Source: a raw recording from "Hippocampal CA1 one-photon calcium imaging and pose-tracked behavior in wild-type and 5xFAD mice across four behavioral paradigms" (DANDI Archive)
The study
The collection was made to ask how CA1 cells represent place, movement, objects and context across days, genotypes and treatments (saline or MK-801). Mice explored open fields or did a contextual fear task: 5 min chamber pre-exposure, footshock 7 days later, memory test 7 days after that.

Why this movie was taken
It is one of many sessions, not chosen for what it shows. Wild-type male F32, 12 months old, moves freely during pre-exposure, before any shock or injection in this task. Dorsal CA1 is imaged through a GRIN lens with a head-mounted miniscope; GCaMP6s (AAV, CAG promoter) brightens as calcium rises. Left: fluorescence, fixed contrast. Right: local dF/F above each pixel's 30th percentile, diffuse background removed (black 0, white +37.2%), so field-wide changes show only on the left. The 59.43 s clip starts 142 s into the session; 178 frames, each averaging 10 raw frames (about 0.33 s), rigidly motion-corrected; pixels 2.5 µm. The mouse is not visible. Scored freezing: 18.7-19.8 and 28.1-31.9 s; the 2 s body motion index ranges from 18 (30-32 s) to 1030 (40-42 s).

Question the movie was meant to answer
Which CA1 cells change fluorescence, where and when, and is there any relation to the mouse's movement or freezing?

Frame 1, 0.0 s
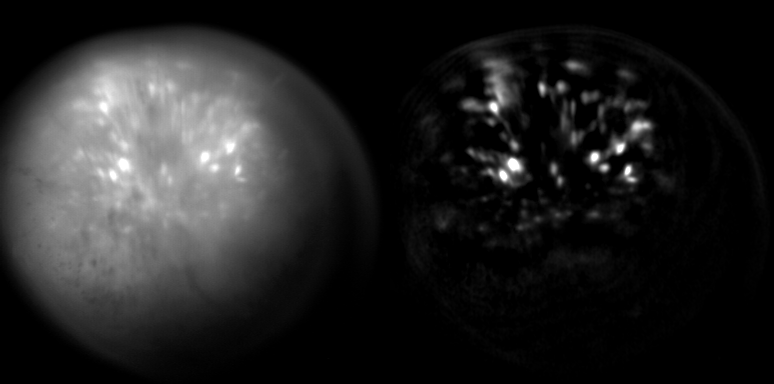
Pyramidal neurons of dorsal CA1 make up most of this system. They fire in brief bursts, shaped by CA3 and entorhinal input and by local inhibition, and many are known from other work to be place cells. Each burst opens voltage-gated calcium channels, and calcium binding brightens GCaMP6s, whose slow decay leaves a glow for a second or more. CAG is not neuron-type specific, so some lit cells could be interneurons. The mouse is exploring a chamber not yet paired with shock, and the movie asks which cells become active, and whether that follows movement or freezing.

The network is already active, with only a subset of labelled cells strongly raised above their own baselines. The strongest are compact, soma-sized spots, notably a neighbouring pair on one side of the field's upper half and a looser group on the other, among many weaker cells. Their bursts probably began before the clip. Thin streaks beside some somata may be dendrites, but the radial stretching could also be lens distortion. A diffuse patch near the upper edge is probably neuropil or out-of-focus cells. The lower field shows little local signal, which could reflect poor focus or labelling as much as silence.

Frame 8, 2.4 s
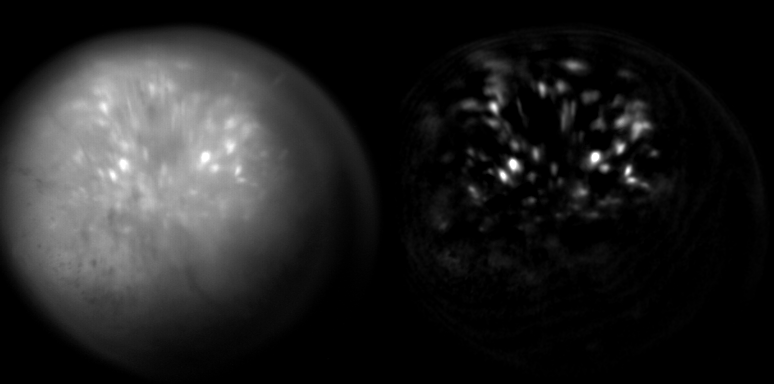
The active set is turning over cell by cell: some neurons are ending their calcium transients while others begin, as expected if each receives its own mix of excitation and inhibition. The diffuse patch near the upper edge fades gradually across the interval, and two members of the looser group dim, consistent with calcium clearance and slow GCaMP6s decay after firing has eased. Meanwhile a cell just inward of the bright pair appears within about a second, and a softer spot below the centre rises from about 1.7 s. Several cells beside the looser group also brighten late, and one of that group's brightest members strengthens, probably through renewed spiking.

The bright pair stays high, suggesting continued firing or a large, slowly decaying calcium load. A thin streak also emerges without an obvious bright soma, possibly a dendrite, though a stretched, out-of-focus cell remains plausible. No freezing is scored here, but without position data these changes cannot be assigned to place or movement.

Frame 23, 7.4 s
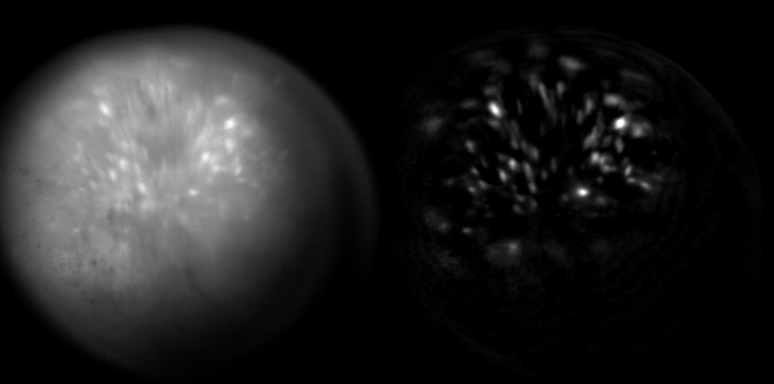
CA1 activity passes to a largely different set of strongest cells, while the earlier leaders wind down. The bright pair fades steadily from about 3 s, as if firing had eased and calcium was being pumped out faster than it entered. On the opposite side, the looser group's brightest member stays high until about 5.4 s, probably sustained by further spikes, then falls.

From about 5.5 s an outer member of that group, which had flared and partly faded, rises again to a stronger peak by 7.1 s. A compact cell below the centre begins near 5.0 s and is strong by 6.7 s, where the earlier soft spot had only partly faded; it could be the same cell firing again or a sharper neighbour at another depth. Another cell toward the upper edge strengthens by 7.4 s. Elongated signals also come and go separately, perhaps dendrites or stretched somata.

The mouse moves vigorously at 2-4 s, when tissue-wide fluorescence is high (peaking at 3.0-3.4 s), before dipping about 5% by 5.5 s as movement slows. Population or neuropil drive could be following movement, but a single episode cannot show that, and individual cells rise and fall throughout.

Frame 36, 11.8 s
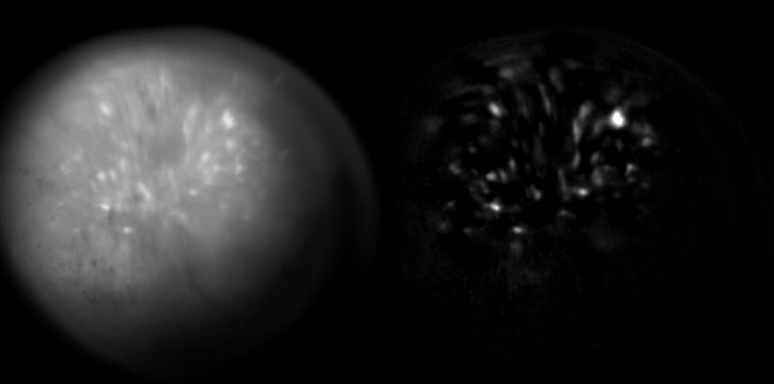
One CA1 burst is handed from a cell to its near neighbour while the earlier leaders wind down. The outer member of the looser group dims until about 10.4 s. At 10.7-11.1 s a second peak appears beside it, about 20 µm away, roughly a soma's width, and by 11.8 s this is the strongest signal in the field. Other bright cells stay put, so a newly firing, partly overlapping neighbour is likelier than tissue shift. The steep rise suggests a burst whose calcium influx outpaces clearance.

The compact cell below the centre instead fades slowly across the interval. The brightest cell on the opposite side first strengthens a little, to about 8.4 s, then fades too, probably with some continued spiking slowing the decline. Two compact cells on that opposite side, lower down, switch on within about a second, by 11.8 s. Elongated signals also strengthen, one beside the fading central cell and another inward of the looser group; these could be dendrites or distorted somata.

These onsets occur without scored freezing and while tissue-wide fluorescence is flat or falling, favouring separate cell-level inputs over a common surge.

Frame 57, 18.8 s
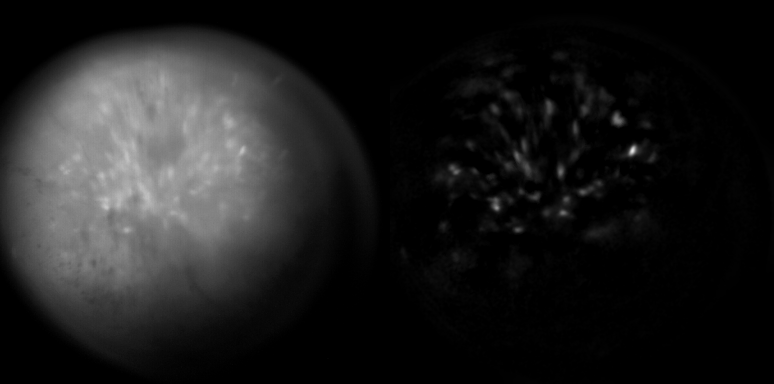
Activity moves from one dominant cell to a succession of elongated elements. The strongest cell in the looser group stays near its peak until about 14.1 s, then fades over nearly five seconds, consistent with reduced firing and slow calcium clearance. Inward of it, stretched signals peak one after another toward the centre, from about 14.8 to 17 s over some 155 µm, roughly 70 µm/s. Each brightens and fades in place, and a fainter sequence runs outward to the upper edge by 17.8 s. This is far too slow for an action potential travelling along one dendrite, so successive activation of different cells or processes is likelier. Slow calcium microwaves reported after synapsin-driven viral GCaMP expression in CA1 travel at only 5-25 µm/s (PMC11265795), so they fit less well; a focus shift is possible, but the static tissue texture stays sharp. Streaks on the opposite side of the centre strengthen from about 16.5 s.

A compact outer cell starts to brighten at 17.5 s and is almost at its peak by 18.5 s, just before freezing is scored at 18.7 s. Its burst therefore began about a second before the scored freeze. It could accompany slowing down, but one coincidence does not establish that, and there is no matching surge across the other cells.

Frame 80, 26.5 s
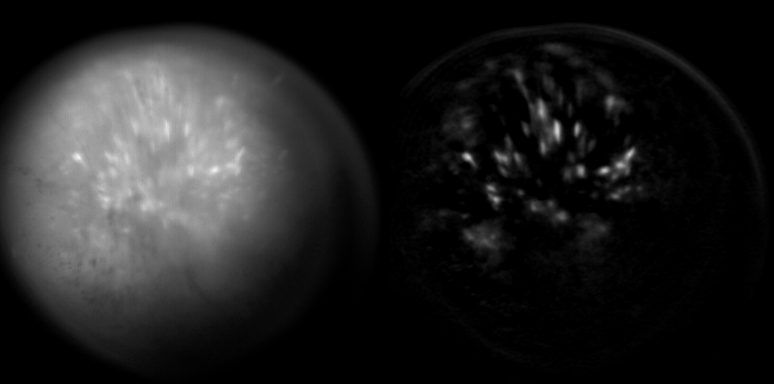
CA1 shifts from staggered firing to a much broader rise, in which many cells brighten together. Until about 25.2 s, turnover continues cell by cell. The outer cell that stood out at the first freeze already begins to dim during that freeze and keeps fading over the next few seconds, consistent with slow calcium clearance. An elongated element beside the centre peaks near 21.5 s, and a compact group and a rounder cell below the centre are raised by 22.8 s. A cell inward of the looser group then strengthens by 25.2 s.

By 26.5 s, elongated elements above the centre and cells on both sides have brightened, and so has the unsubtracted tissue fluorescence. Shared excitatory drive or a brief release from inhibition could recruit somata and neuropil together. However, the lens margin also lights up from 25.9 s and shifts by about 3 µm against the tissue, so displacement probably contributes. The mouse is slowing at this point, so the rise is not driven by vigorous movement; it precedes the freeze scored from 28.1 s, but one such sequence cannot link them.

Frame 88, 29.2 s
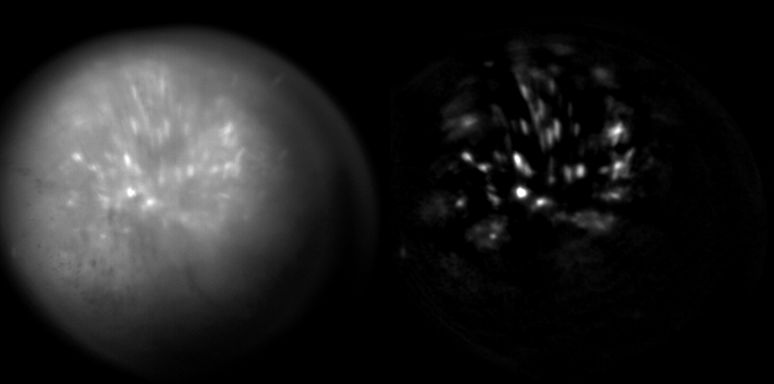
CA1's broad rise peaks and then narrows to a few strong bursts as the mouse stops moving. Tissue-wide fluorescence climbs to its maximum at about 27.2 s, roughly 14% above its level before the rise, and then recedes. By then the lens margin has returned to place and its glow is fading, and many cells stay raised, so displacement alone is unlikely to explain the rise. The elongated group above the centre stays bright to about 27.5 s, then fades, consistent with eased firing and slow calcium clearance.

An elongated cell beside the centre strengthens from about 27.5 s, as does a cell in the upper part of the looser group, both before the scored freeze at 28.1 s. A compact cell below the centre is still faint at 28.2 s and by 28.9 s is the strongest signal, while its neighbour, raised since 27 s, strengthens only slightly again. These rises in separate places, with other cells steady or dimming, favour selective recruitment over refocusing. Immobility is known to favour synchronous sharp-wave ripple firing in CA1, which could contribute, but this sampling cannot resolve ripples. The mixed timing around freeze onset does not establish a freezing response.

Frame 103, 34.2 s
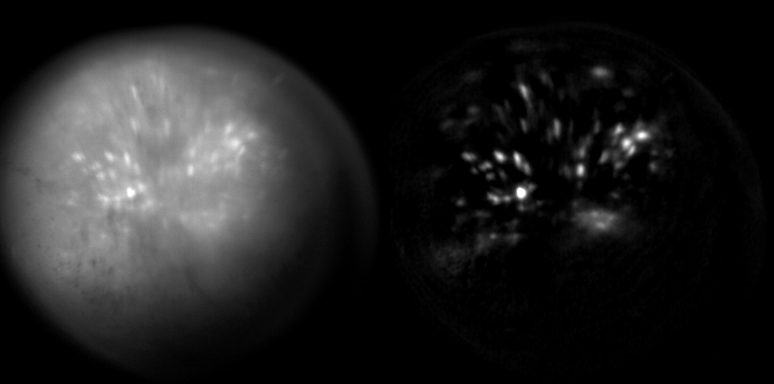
CA1 holds a fairly stable active set through the stillest part of the clip, then recruits a different group after freezing ends. The compact cell below the centre stays intensely bright for the whole five seconds, with a plateau also in the unsubtracted fluorescence, which suggests repeated spiking keeps calcium entering nearly as fast as it is cleared. Its neighbour fades steadily, to under half by 31.6 s, so the two cells probably do not share one drive. A cell beside the central elongated one strengthens from about 30 s, while the mouse is still frozen, so immobility does not silence CA1.

Scored freezing stops at 31.9 s, and about 1.3 s later, at 33.2-33.6 s, several outer cells of the looser group rise abruptly together, along with small cells beside the persistent one and a diffuse patch below the centre, probably neuropil or out-of-focus cells. Tissue-wide fluorescence climbs about 5% with them, while the lens margin and the static tissue texture hold still, so shared calcium entry is likelier than tissue shift. Resumed movement or changing spatial input could recruit them, but this single transition cannot establish a movement response.

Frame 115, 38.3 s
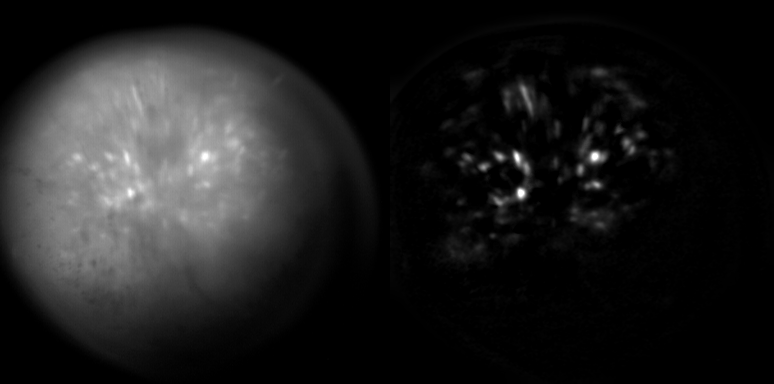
CA1 hands activity inward from the outer cells of the looser group, while the persistent compact cell slowly winds down. The outer cells and the diffuse patch below the centre fade together over about four seconds, consistent with eased firing and calcium clearance after their shared rise. A small cell inward of the group appears near 35.6 s, peaks by about 36.9 s and then dims slightly. Just above it, another brightens from 36.9 s and is among the strongest in the field by 38.3 s, probably through a fresh burst. On the opposite side, an elongated cell also strengthens from about 36.9 s.

The compact cell has stayed bright for over nine seconds, from freezing well into the period after it, so its activity is not tied to immobility alone. A thin streak above the centre sharpens at 37.6 s, perhaps a dendrite, but the lens margin glows too, so a slight focus shift could contribute. The staggered onsets, without scored freezing, do not reveal a common movement signal.

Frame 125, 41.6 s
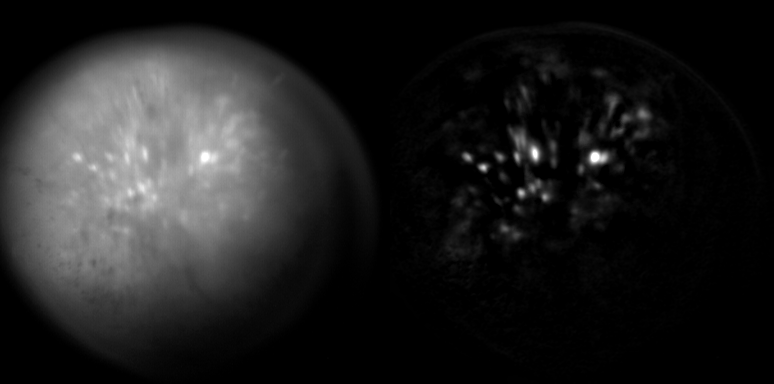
CA1 keeps handing activity from cell to cell as the mouse enters its most vigorous movement, with no population-wide surge, though tissue-wide fluorescence climbs about 5% by 40.6 s. The inner cell of the looser group gains strength by 39.3 s. An adjoining cell flares beside it from about 38.9 s, peaks around 40.0-40.6 s and then dims while the first stays bright, so the two are probably separate neurons with overlapping bursts.

On the opposite side, the elongated cell active earlier fades, while a cell just inward starts at about 39.3 s and is among the strongest by 40.3 s. Both are visible together at 40.0 s, which favours a new burst over tissue shift. The long-active compact cell continues to decline, consistent with eased firing and calcium clearance.

Outer cells of the looser group brighten diffusely from about 40.6 s, and streaks beside the new cell follow by 41.6 s. The lens margin moves by less than a micrometre through this movement and glows only faintly at 41.6 s, so displacement is a minor concern. The two strongest onsets begin before the peak-motion window (40-42 s), while speed is still building, and other cells dim within it; changing position could explain them equally well.

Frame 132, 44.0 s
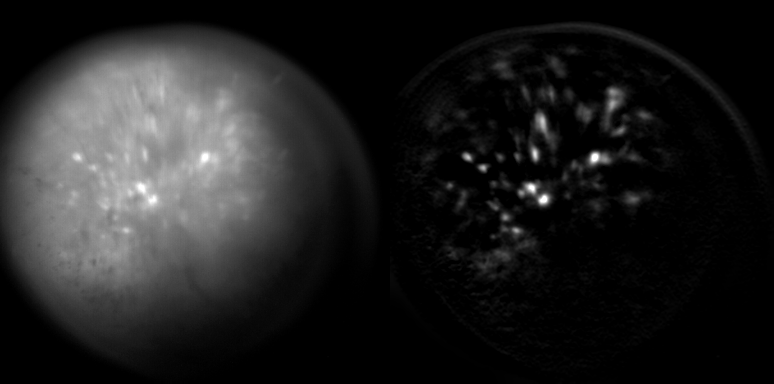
CA1 recruits neighbouring cells below the centre one after another, just as the most vigorous movement ends. In this cluster, a middle cell brightens from 42.0 s and is strong by 42.3-43.0 s. An adjacent cell on its inner side climbs more gradually and overtakes it by 44.0 s, while the first stays bright. Their different time courses suggest separate bursts, perhaps with partly shared input. Both rises begin before the lens-margin glow and grainy lower-field residuals appear at 43.0 s, so displacement is unlikely to be their main cause.

The elongated cell beside the centre fades over about two seconds, consistent with eased firing and calcium clearance, while the looser group's inner cell declines only slightly. That group's outer streaks strengthen as the margin glow begins, so a focus shift may contribute. Above the centre, an elongated element emerges by 43.6 s and brightens sharply by 44.0 s without a comparable margin change, favouring a fresh local calcium rise. This mix of rising and fading cells does not follow motion uniformly.

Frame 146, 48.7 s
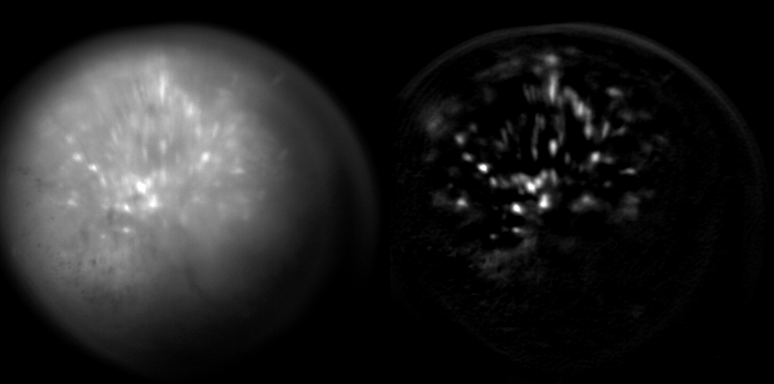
CA1 activity passes through overlapping local bursts, then broadens again, with no freezing scored. From 44.3 s a long element inward of the looser group flares, peaking at 45.0-45.3 s, and a thinner element above the centre rises beside it. The flare coincides with the clip's largest lens-margin shift, about 6 µm, which may exaggerate it; but both elements stay raised after the margin returns at 45.7 s, favouring calcium entry over refocusing. The long element exceeds one soma and fades into a beaded chain by 48.7 s, suggesting several neighbouring cells or processes clearing calcium together, while the one above the centre holds a plateau. A patch between the looser group's inner cell and the lower cluster also rises at 44.3-44.7 s but has mostly faded by 46.3 s.

In that cluster the inner cell dims first, so its middle neighbour leads again by 46.3 s. A compact cell beside the central elongated element appears at 46.7-47.0 s and peaks near 48.0 s, while that element fades.

Between 47.7 and 48.7 s a row along the cluster, a compact cell below it and one opposite the looser group brighten in turn. Shared excitation could recruit them, but the returning margin shift suggests displacement contributes.

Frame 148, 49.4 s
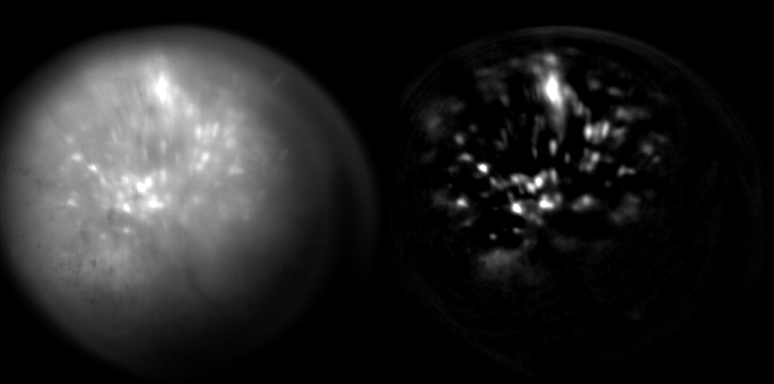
CA1's broad rise turns into a strong local calcium surge above the centre, accompanied by bursts in selected cells. The elongated element there, modest at 48.7 s, brightens and broadens steeply over two-thirds of a second, with a tail toward the centre; the unsubtracted fluorescence rises at the same place. It is too large for one soma, so several neighbouring cells or processes, plus out-of-focus neuropil, are probably filling with calcium together.

At the lower end of the beaded chain beside it, a row of adjacent cells strengthens by 49.0 s and stays bright while the chain's middle weakens, favouring separate activation over a shared rise. In the lower cluster, the middle cell dims as its inner neighbour overtakes it again.

The margin glow recedes as these signals grow, so displacement is an unlikely main cause. The surrounding tissue also brightens slightly, consistent with shared excitation, but without scored freezing this cannot be tied to behaviour.

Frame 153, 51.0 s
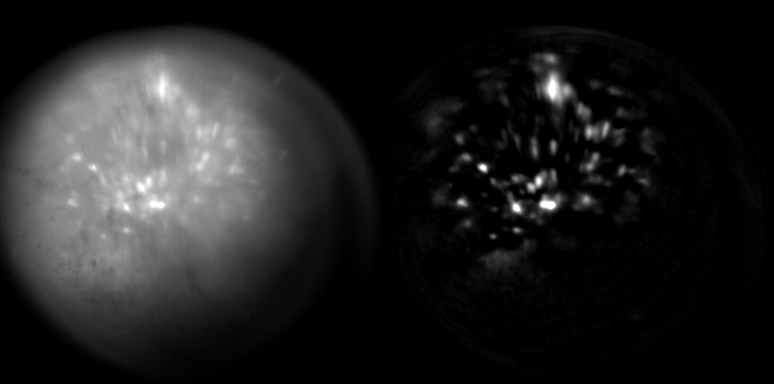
CA1's local surge above the centre peaks near 49.7 s and then subsides, while adjoining cells in the lower cluster fire more strongly. The surge's core narrows and its tail toward the centre fades by 51.0 s, in both the local and unsubtracted fluorescence. This slow decline is consistent with eased firing and calcium clearance, although the saturated display may hide the exact peak. A small element on its flank stays raised and becomes more distinct as the core shrinks, supporting the view that several cells or processes contributed.

In the lower cluster, the brightest spot becomes two-lobed by 50.0 s as its weaker side catches up, and both lobes stay intense to 51.0 s, probably two touching neurons with overlapping bursts. A streak beside the central elongated element also strengthens from about 50.7 s, perhaps a dendrite or stretched soma. The diffuse patch below the cluster fades, so shared drive may be easing while selected cells keep firing. No freezing is scored.

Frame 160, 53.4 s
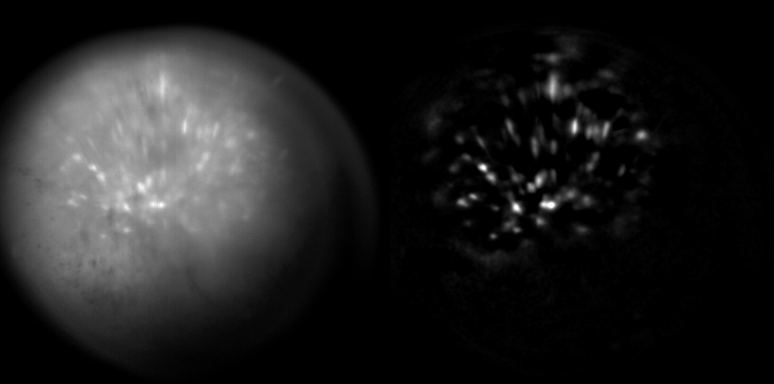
CA1 lets the local surge above the centre run down while individual neurons start new bursts around it. The surge's core dims steadily over the interval, without changing place, and the upper part of the adjoining beaded chain weakens with it, consistent with eased firing and slow calcium clearance. The row at the chain's lower end outlasts both, which supports its being separately driven.

Just inward of that row, a compact, slightly stretched cell appears at 52.7 s and is among the brightest by 53.4 s. A rounder cell on the row's outer side follows at 53.1 s. On the opposite side of the centre, a persistently bright cell is joined at 52.4 s by its inner neighbour, which then holds. Margin glow weakens as these cells rise, so local calcium entry is likelier than displacement.

The touching pair in the lower cluster eases only slightly, probably with continued spiking. No freezing is scored, and these staggered onsets show no shared movement signal.

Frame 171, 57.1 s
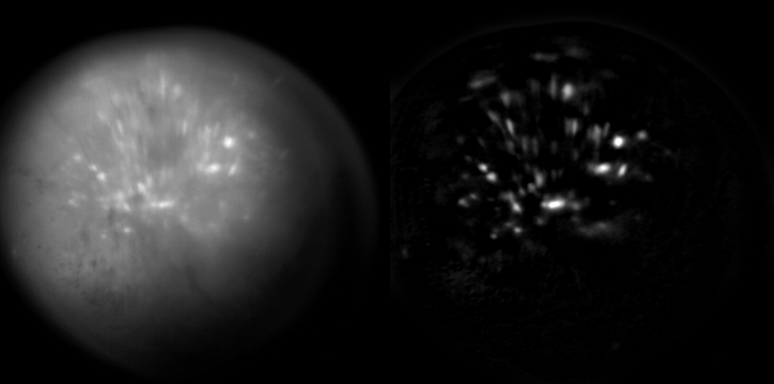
CA1 recruits a new set of cells in and around the looser group, first singly and then several together. The outer neighbour, already active, peaks at 54.1 s and then fades. A rounded cell between it and the row begins as that peak passes, is clear by 54.7 s and strengthens by 55.1 s. It then dims and surges again by 57.1 s, probably two bursts with the second adding calcium before the first has cleared.

Between 55.1 and 55.7 s two adjacent cells just below it, a round element beside the fading surge core and a diffuse patch outward of the lower cluster all rise. The two adjacent cells intensify by 56.4 s, as the cluster's touching pair brightens and broadens outward, perhaps because a further neighbour joins. The lens margin and the static tissue texture hold still while these signals rise and stay high, so shared excitation of a local set is likelier than displacement. The tissue-wide fluorescence does not rise with them. The rounded cell's second rise is not matched by its neighbours, favouring separate bursts.

The stretched cell inward of the row meanwhile fades, consistent with calcium clearance. No freezing is scored, and motion is low by 56-57 s, so this recruitment does not need vigorous movement.

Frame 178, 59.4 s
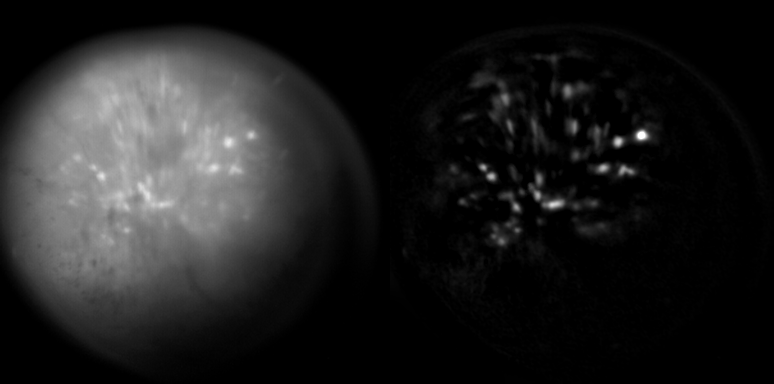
CA1 ends the clip by passing the lead from the rounded cell in the looser group to its outer neighbour. That neighbour, dimmed after its earlier burst, is clearly rising again by 57.8 s and is the field's brightest by 58.4 s, then holds, as if a second burst drove calcium in faster than it cleared. The rounded cell dims steadily beside it. Both are visible throughout, so two neurons with offset bursts are likelier than tissue shift.

The lower cluster's touching pair also fades, consistent with eased firing, while a small element on its inner side strengthens from 58.4 s. Of the two adjacent cells, one dims and the other gains an outward arm by 58.8 s, perhaps a neighbour or dendrite. Streaks on the opposite side broaden diffusely, probably neuropil or a focus shift.

No freezing is scored. Across the clip, staggered local bursts dominate over occasional broad rises. Individual cells show no dependable link to motion or freezing; tissue-wide fluorescence tends to be higher when the mouse moves more, but not consistently, and without position data place coding remains untested.

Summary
CA1 neurons fire brief bursts shaped by excitatory input and local inhibition; calcium entry brightens GCaMP6s, which fades over seconds as calcium is cleared. Here, a changing minority of labelled cells carried most of the activity. A bright pair and a looser group on the opposite side led at 0 s and were fading by about 7 s. Neighbours took over at 11.1-11.8 s, elongated elements at 14.8-17 s, and an outer cell from 17.5 s. Tissue-wide fluorescence rose with many cells to a peak at 27.2 s, starting during a small tissue shift but outlasting it, then activity narrowed by 28.9 s to a few strong bursts. One compact cell stayed bright through freezing and declined slowly past 38 s. A group of outer cells rose together at 33.2-33.6 s. Staggered bursts continued around the strongest movement (40-42 s), followed by recruitment in the lower cluster by 44.0 s. A site above the centre rose at 44.3-45.3 s, surged from 48.7 s to a peak near 49.7 s, then subsided. The lead finally passed between neighbours in the looser group at 57.1-59.4 s.

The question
Partly answered. The movie clearly shows which sites change and when: compact soma-like signals, elongated elements and diffuse patches, mostly in the upper and central field. Cell identity is less certain where signals overlap or the tissue shifts (about 26, 43-45 and 48-49 s, by a few micrometres). Tissue-wide fluorescence was on average higher in 2 s periods with more movement (rank correlation 0.55), but the link was strong only in the first and last thirds, absent in the middle, and ran from 0.34 to -0.33 in three other wild-type pre-exposure clips and was 0.14 in this mouse's later memory test. It is suggestive, not established. The broad peak at 27.2 s came while the mouse was slow, and mean fluorescence in freezing and outside it was nearly equal. Of 96 measured sites, 6 rose and 3 fell with movement, where about 3 each would be expected by chance. One outer cell began to rise about a second before the first scored freeze, and the two strongest onsets near peak motion began at 38.9-39.3 s, before the 40-42 s window. Two freezes and no position data cannot exclude behavioural or place tuning.

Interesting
1. Elongated elements peaked in turn toward the centre, about 155 µm in just over 2 s (14.8-17 s, about 70 µm/s), with a fainter outward sequence. Each stayed in place, and the pace exceeds the 5-25 µm/s reported for aberrant calcium microwaves (PMC11265795), so successive cell activation is likelier. Confidence in a travelling event is low. Test whether the sequence recurs in full-rate data, and compare GCaMP titres and simultaneous calcium-independent fluorescence.

2. The surge above the centre (48.7-53.4 s) grew to a bright footprint of about 4,700 µm², exceeded one soma, and appeared in the unsubtracted fluorescence too. It rose along its length almost together and did not travel, unlike the 200-300 µm moving microwaves. It could reflect local co-activation of somata, processes and neuropil. I am fairly confident in a local calcium rise, but not in its source. Two-photon imaging with neuron-restricted expression and local field recording could separate dendritic, population and abnormal wave-like events.

3. One compact cell stayed strongly bright from 28.9 s across freezing and into movement, fading only slowly past 38 s while its neighbour had more than halved by 31.6 s. Sustained pyramidal firing or an interneuron is possible. Persistence is clear; cell type is not. Test with cell-type labelling, spike recording and position tracking.

